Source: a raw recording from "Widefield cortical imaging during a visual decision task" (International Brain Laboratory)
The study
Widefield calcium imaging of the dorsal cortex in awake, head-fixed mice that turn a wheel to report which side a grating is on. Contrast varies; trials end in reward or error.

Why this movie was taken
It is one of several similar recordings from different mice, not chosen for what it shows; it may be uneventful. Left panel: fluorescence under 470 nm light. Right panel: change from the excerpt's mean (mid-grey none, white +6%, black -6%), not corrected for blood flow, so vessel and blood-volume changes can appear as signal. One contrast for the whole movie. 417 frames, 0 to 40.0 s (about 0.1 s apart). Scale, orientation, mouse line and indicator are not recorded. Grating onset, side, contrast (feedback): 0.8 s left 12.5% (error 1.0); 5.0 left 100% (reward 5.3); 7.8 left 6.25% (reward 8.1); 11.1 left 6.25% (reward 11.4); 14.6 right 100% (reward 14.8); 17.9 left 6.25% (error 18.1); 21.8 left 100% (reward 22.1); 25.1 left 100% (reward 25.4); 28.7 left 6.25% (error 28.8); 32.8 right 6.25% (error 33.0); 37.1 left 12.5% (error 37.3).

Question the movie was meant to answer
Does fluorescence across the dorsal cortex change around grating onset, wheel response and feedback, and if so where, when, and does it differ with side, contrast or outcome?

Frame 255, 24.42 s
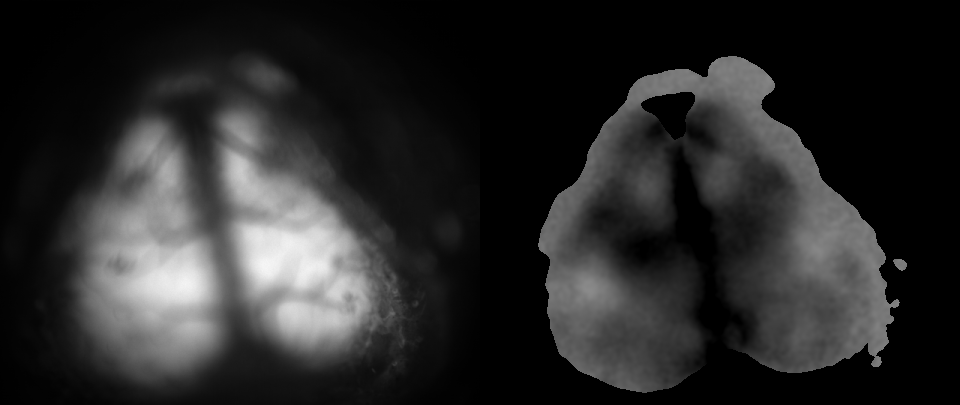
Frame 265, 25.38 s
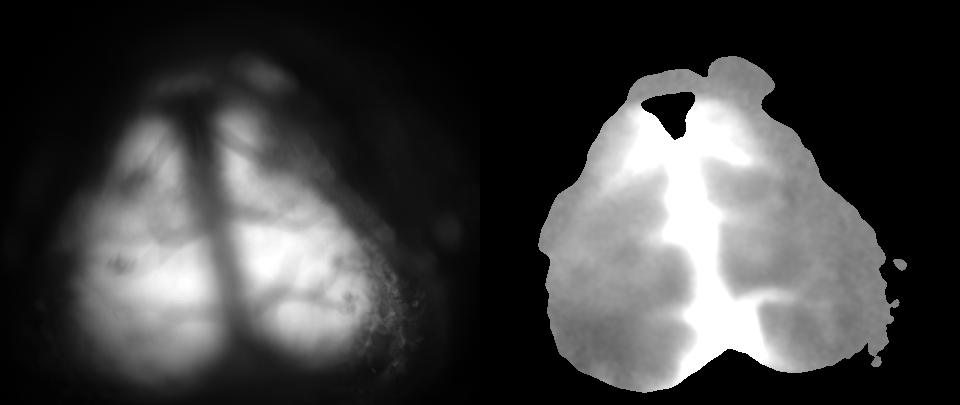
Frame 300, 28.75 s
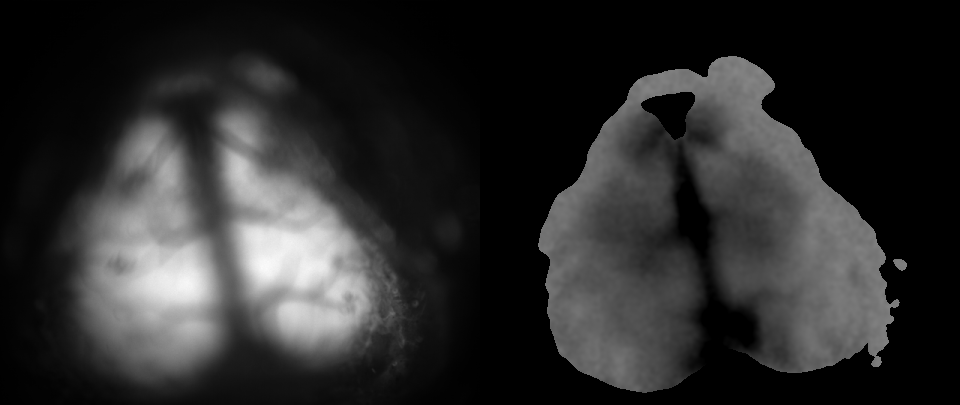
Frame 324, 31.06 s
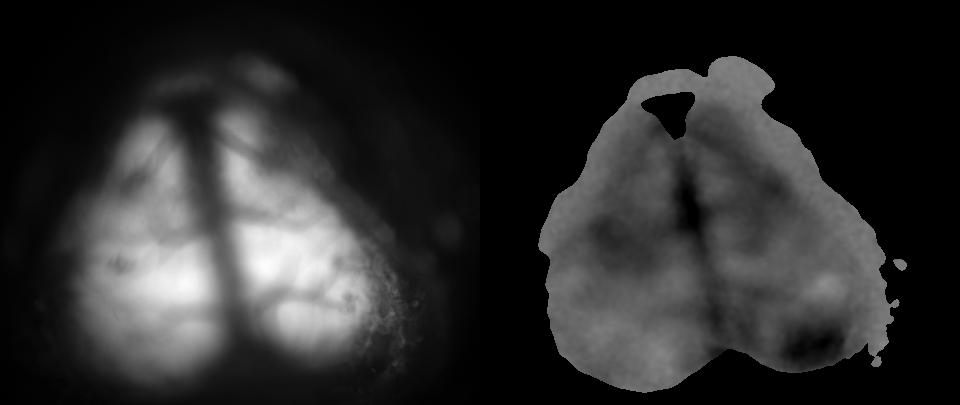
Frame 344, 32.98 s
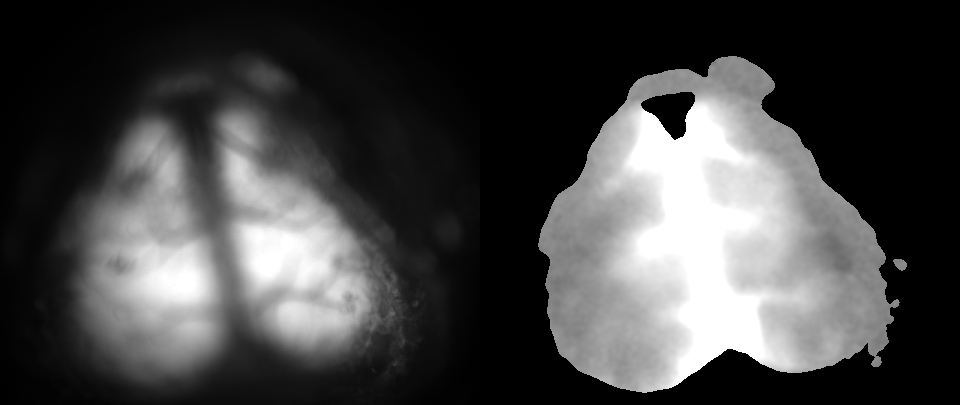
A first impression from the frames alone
A single near-global activation about 0.6 s after an error, unlike any other event in the excerpt. Seen: after the usual vein flash and limb patches of the 28.8 s error, fluorescence passes the display ceiling over most of cortex within one frame at about 29.4 s. It stays high for about 0.8 s and is gone by about 30.5 s. Raw cortex also brightens while the surface vessel pattern stays in place, which favours calcium over displacement. Nothing similar follows the other four errors or six rewards. Inference: a vigorous struggle or an arousal surge is likeliest. Abnormal synchronous discharge, as reported in some GCaMP lines, is possible but less typical because this event is single, long and includes posterior cortex.

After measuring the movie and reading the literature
Whole cortex brightens once after a wrong choice
About 0.6 s after one wrong choice (one of five in this recording), most of the visible surface of the mouse's cortex brightened by about 10% for just under a second; another mouse showed a similar brightening before its first trial, so the likeliest but untested reason is movement or arousal, not the mistake.

Not testable here, and decisive: whether the mouse moved (no wheel, lick, paw, face or pupil data), how much of the signal is blood (no 405 nm channel), and how often such events occur in the session.

What is seen: at 28.8 s this mouse errs on a faint left grating. The midline veins brighten and two lateral patches, probably limb cortex, follow. About 0.6 s later fluorescence rises over most visible cortex. The raw mean peaks 11.5% above baseline, 94% of cortical pixels exceed +6%, and more than half stay there for nine frames; seven other moments do so for one or two frames. This follows 1 of 5 errors and 0 of 6 rewards.

Could processing have made it? The right panel subtracts the excerpt mean and clips at +6%, which exaggerates uniformity, but the raw panel shows the rise, clipped in up to 7.6% of bright pixels. Displacement and sharpness loss are smaller than at ordinary flashes, and tissue outside cortex rises 0.9-3%. "Unlike any other" holds only for this 40 s excerpt.

What it is made of: ordinary flashes follow vessels (8 of 8 measured). The event plateau has about twice the tissue signal and a weaker vessel signature, and the decay keeps 5.4% with none. Medial posterior, visual and lateral residuals after midline regression exceed every other moment in 6 of 6 ROIs. Against this, the event map overlaps strongly with flash maps (r 0.80-0.92), its onset is partly vessel-like, its rise is no steeper than other flashes, and limb and right frontal cortex are not exceptional. I infer calcium activity plus a venous component; axial movement and blood volume are not excluded.

Is error needed? FD_28 shows 92% of cortex above +6% before its first grating, though its peak is more vessel-like. The two others have nothing as large. None of the 4 errors in those mice is followed by such an event 0.5-1.8 s later.

Why it happened: inferred, not shown. The midline stays bright for 10 frames here, 2-3 after the other four errors, 10-16 after rewards. If the midline flash marks movement, the mouse moved again; this is partly circular because the event lights the midline.

Nearest known work is PMC8186564, in which movement and licking activate dorsal cortex globally, with PMC8324299 in a wheel task. Epileptiform events are briefer, recurrent and antero-lateral; less likely, not excluded. The record has no paper.

Conclusion: one real, large event in one mouse, about 65% likely a movement or arousal bout of a known kind. What is new is only the example.

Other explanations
1. Blood volume or axial brain movement alone, about 15%. For: 470 nm is uncorrected; GFP-only tissue brightens at locomotion onset, about 1% in two-photon V1, and widefield GFP responses are described as similar; onset and midline vessel signature. Against: vessel-independent decay, size, smaller sharpness loss and displacement than at ordinary flashes. Needs 405 nm; cannot be run here.
2. Abnormal epileptiform discharge, about 8%. For: >10%, bilateral, frontal included, mouse line unknown. Against: published events are brief, recur above 0.1 Hz, and are strongest antero-laterally, usually weaker or rarer in visual and retrosplenial cortex; here 1 event in 40 s, 0.92 s wide, large posteriorly, weakest laterally. One in 40 s is only weak evidence on rate. Needs LFP or the full session.
3. Error-evaluation signal without movement, about 7%. For: follows an error. Against: 1 of 5 errors here, 0 of 4 in the other mice.
4. Light step, about 1%: outside tissue rises only 0.9-3%.
Remainder, about 4%: something else.

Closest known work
Nearest: PMC8186564 (opened in passages). Widefield calcium in a visual task is global at choice execution and licking, follows body-camera movement and includes retrosplenial and midline areas. Differs: lick task, trial averages, no single post-error event.
PMC8324299 (opened in passages): wheel task; action-execution correlates everywhere, strongest in motor and somatosensory cortex. Differs: around choice, not after feedback.
PMC9512619 (opened in passages): fidgets broadcast homogeneously across visual areas. Differs: two-photon, passive mice.
PMC11931294 (opened in passages): early haemoglobin decrease in draining veins at locomotion onset. Similar in kind to the midline flash; no calcium, different event.
PMC12119086 (opened in passages): GFP-only responses, the caveat for uncorrected signals.
PMC5604087 (opened in passages): epileptiform widefield events; similar amplitude, different duration, recurrence and region.
Left as new: only this single example, with delay and spread measured; no new phenomenon.

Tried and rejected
Display clipping as the cause: rejected, the raw panel shows the rise, itself clipped. Duplicated frames: none. In-plane motion and defocus: no excess over ordinary flashes; controls recovered an injected 0.2 px shift and detected a 0.5 px blur (0.983) and 1 px blur (0.930). An earlier contrast dip included clipped pixels and was replaced. Illumination step: rejected. Simple repeat of the feedback flash: maps overlap strongly (r 0.80-0.92), but posterior residuals remain. Five-map template fit, R2 0.97 uncentred with large opposite-sign coefficients: given no weight. Dependence on side, contrast or outcome: untestable with one event. First version's wording corrected: six, not nine, brightest frames; the other mice's errors number four.

